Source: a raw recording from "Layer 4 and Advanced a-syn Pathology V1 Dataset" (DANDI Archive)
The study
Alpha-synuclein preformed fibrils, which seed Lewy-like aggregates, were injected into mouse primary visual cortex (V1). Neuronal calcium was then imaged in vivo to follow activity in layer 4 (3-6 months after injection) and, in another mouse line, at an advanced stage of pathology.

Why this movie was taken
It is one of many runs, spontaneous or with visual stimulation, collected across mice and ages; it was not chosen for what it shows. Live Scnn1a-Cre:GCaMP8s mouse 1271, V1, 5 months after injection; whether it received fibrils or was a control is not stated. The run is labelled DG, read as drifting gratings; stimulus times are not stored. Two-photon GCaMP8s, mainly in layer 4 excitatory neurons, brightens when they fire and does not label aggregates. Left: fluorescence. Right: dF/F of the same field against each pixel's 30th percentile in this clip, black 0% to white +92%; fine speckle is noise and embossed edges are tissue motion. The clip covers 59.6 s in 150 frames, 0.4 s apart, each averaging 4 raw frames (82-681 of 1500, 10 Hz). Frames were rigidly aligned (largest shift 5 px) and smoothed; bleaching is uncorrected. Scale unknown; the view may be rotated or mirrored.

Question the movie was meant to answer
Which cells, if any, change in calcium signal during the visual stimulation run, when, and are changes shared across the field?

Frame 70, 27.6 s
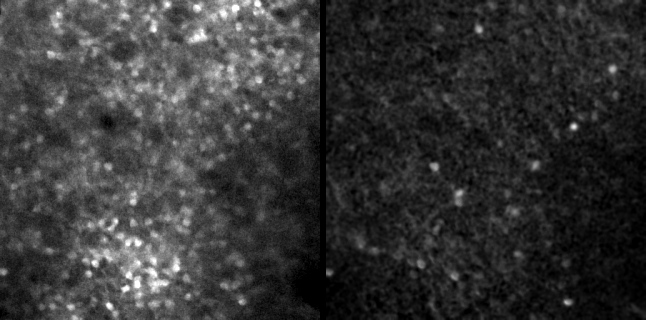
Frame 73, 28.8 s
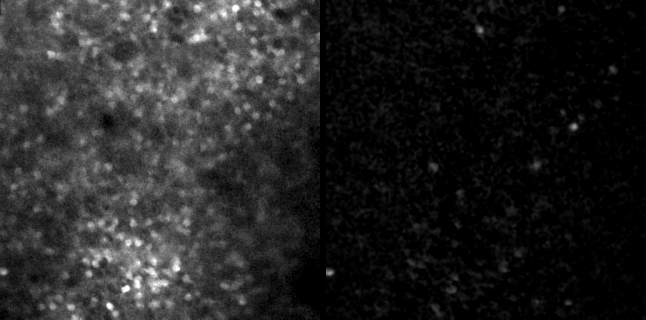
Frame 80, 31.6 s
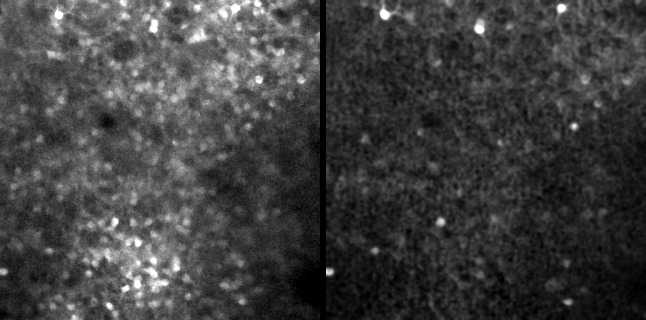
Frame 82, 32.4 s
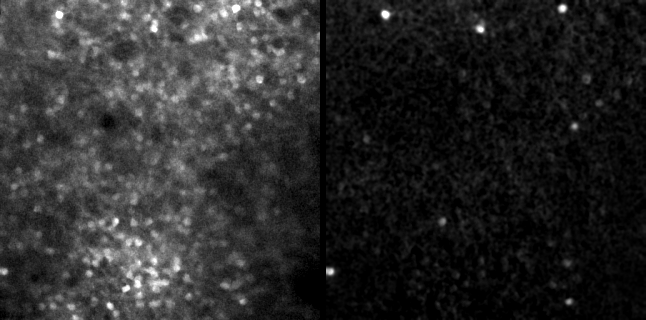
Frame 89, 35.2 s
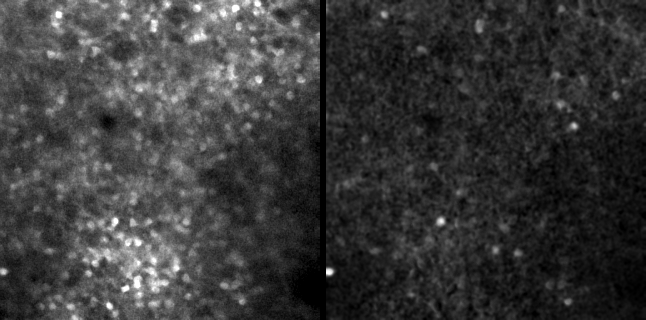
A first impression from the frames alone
A second recurring group: the same three somata stand out at 34.0 s and again at 54.4 s against a near-silent background. Seen: at 34.0 s the close-up shows mainly the edge soma, the weak soma up and right of it, and the soma at the cluster's upper margin. At 54.4 s somata at the same three positions again stand out, much fainter, with little else active. The weak soma is also faintly visible at 0.0-1.6, 27.6-35.2 and 58.8 s, overlapping several active periods of the edge cell. The notes follow the two stronger cells but never describe the weak partner. Inference: this may be an ensemble separate from the mid-field trio, with shared tuning or lateral coupling. The interval of about 20 s is close to five of the 4 s neuropil cycles, so return of one stimulus condition is conceivable.

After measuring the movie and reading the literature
Three brain cells brighten together without a joint return
Three nerve cells in a mouse's visual cortex brightened together at 34 seconds along with other cells; they are faintly visible again at 54 seconds, but without rising together, so one minute of film gives no good sign that they form a group of their own.

The reader saw three somata in the lower left of a layer 4 field at 34.0 s and again at 54.4 s, and suggested a second ensemble, perhaps recalled by a grating after 20 s. What drives the cells cannot be tested: stimulus times, behaviour and treatment are not stored, and only 600 of 1500 raw frames are in the clip.

What was seen is partly right. All three are among the 16 brightest of 166 active somata at both times, and they are the only three that are. Yet 37% of frame pairs at least 6 s apart share three or more.

The first event is real. The cells stand 20, 5.5 and 7 SD above baseline, with onsets at 33.6 s. It is part of something wider: 10 of 166 somata rise by more than 4 SD, the largest rises being elsewhere.

The second is not a joint event. At 54.4 s, 0 of 3 cells are rising, and the best joint rise nearby is no better than that of random triplets in 3 of 3 windows. The edge cell is fading from a transient begun at 49 to 50 s. The weak and top cells have small rises between 53.6 and 55.2 s. A dim field with 93% of the panel clipped helps them stand out, but they remain in the top 16 after bleach correction, so this is not display alone.

Are the three linked? Edge and top are (r 0.54 after motion and global regression, 0 of 111 shifts as high). The weak cell's links are significant before that correction and marginal after it (p 0.07 and 0.10). Three-way coactivity is 10 of 150 frames, p 0.066, and the three fall in separate clusters at every cut. The trio's mean correlation is in the top 0.5% of random triplets, but it was picked by eye for coactivity. Triplets this correlated occur in 5 of 5 other movies.

The 20 s idea fails: the edge cell is anticorrelated with itself at that lag (-0.43). Two of three cells resemble themselves at 32 s, but population support is near zero and appears in 2 of 5 grating movies, while the spontaneous run also reaches p 0.05.

The best account is ordinary shared activity; its driver is inferred. Averaging and the baseline could not create the 34.0 s rise. The nearest opened paper describes correlated triplets in V1 layer 2/3 under gratings; layer 4 is the only difference, and one clip adds nothing firm. Nothing here bears on pathology.

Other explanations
1. Separate ensemble or lateral coupling. For: edge-top correlation. Against: three clusters, equally correlated outsiders, no joint rise at 54.4 s. Coupling itself is untested. About 5%.

2. Return of a stimulus condition after 20 s. For: the 4.0 s field rhythm is about 20 times neighbouring power. Against: self-correlation at 20 s is -0.43 (edge), -0.13 (weak), +0.23 (top), i.e. 1 of 3 positive. About 3%.

3. A 32 s (8 x 4 s) sequence. For: self-correlation 0.80 (edge) and 0.44 (weak), 2 of 3 cells; population similarity above null in 2 of 5 grating movies. Against: top 0.11; values about zero (-0.003 and 0.021); the same mouse's other grating run gives p 0.09, mice 1161 and 1998 give 0.60 and 0.89; the spontaneous run also reaches p 0.05, where no sequence is expected; only one recurrence fits in a clip. About 10% as a contributor.

4. Display effect at 54.4 s alone. For: dim field, 93% clipped. Against: the trio remains in the top 16 of 166 after bleach correction. A contributor, not the whole cause.

5. Motion, border or neuropil artefact at 34.0 s. For: edge soma is cut by the border. Against: residual drift at most 0.5 px, events last seconds and survive ring subtraction; edge-top correlation survives motion regression. Below 5%.

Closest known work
Nearest: PMC5955581 (passages opened): layer 2/3 V1 populations during drifting gratings; pairwise co-fluctuations and triplet motifs predict single-trial activity. Same: correlated triplets of excitatory V1 cells under gratings. Differs: layer 2/3, graph statistics over 23 fields, no fibrils.

PMC8376248 (passages opened): recurring coactive ensembles in V1, spontaneous and grating-evoked. Differs: layer 2/3, tracked over weeks.

PMC8643497 (passages opened): pairwise correlations in fibril-seeded mice, unchanged at rest and raised during whisking. Same: fibril seeding, pairwise calcium correlations. Differs: somatosensory layer 2/3, striatal injection, 9 months.

PMC5519560 (passages opened): grating-driven neuropil and cell noise correlations in V1 layer 2/3. Differs: no triplets.

What is left as new: only that the cells here are mainly layer 4, which this one clip does not turn into a finding.

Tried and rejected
Same-cell search in the mouse's two other movies: different fields.
20 s recurrence: rejected at cell level; population similarity at 20 s is above a shuffled null here but about zero (-0.014).
32 s recurrence: inconsistent, and the spontaneous run also reaches p 0.05.
Display effect as the sole cause of the 54.4 s view: rejected after bleach correction; my first draft gave it too much weight.
Correlations without 27 to 40 s: 0.32, 0.32 and 0.16.
Processing of the clip: it averages 4 raw frames and uses a 30th-percentile baseline with bleaching uncorrected. This blurs order within 0.4 s and dims late frames, but cannot create a joint multi-second rise at 34.0 s. The 60 s excerpt limits recurrence tests. A single optical plane was used, no projection.

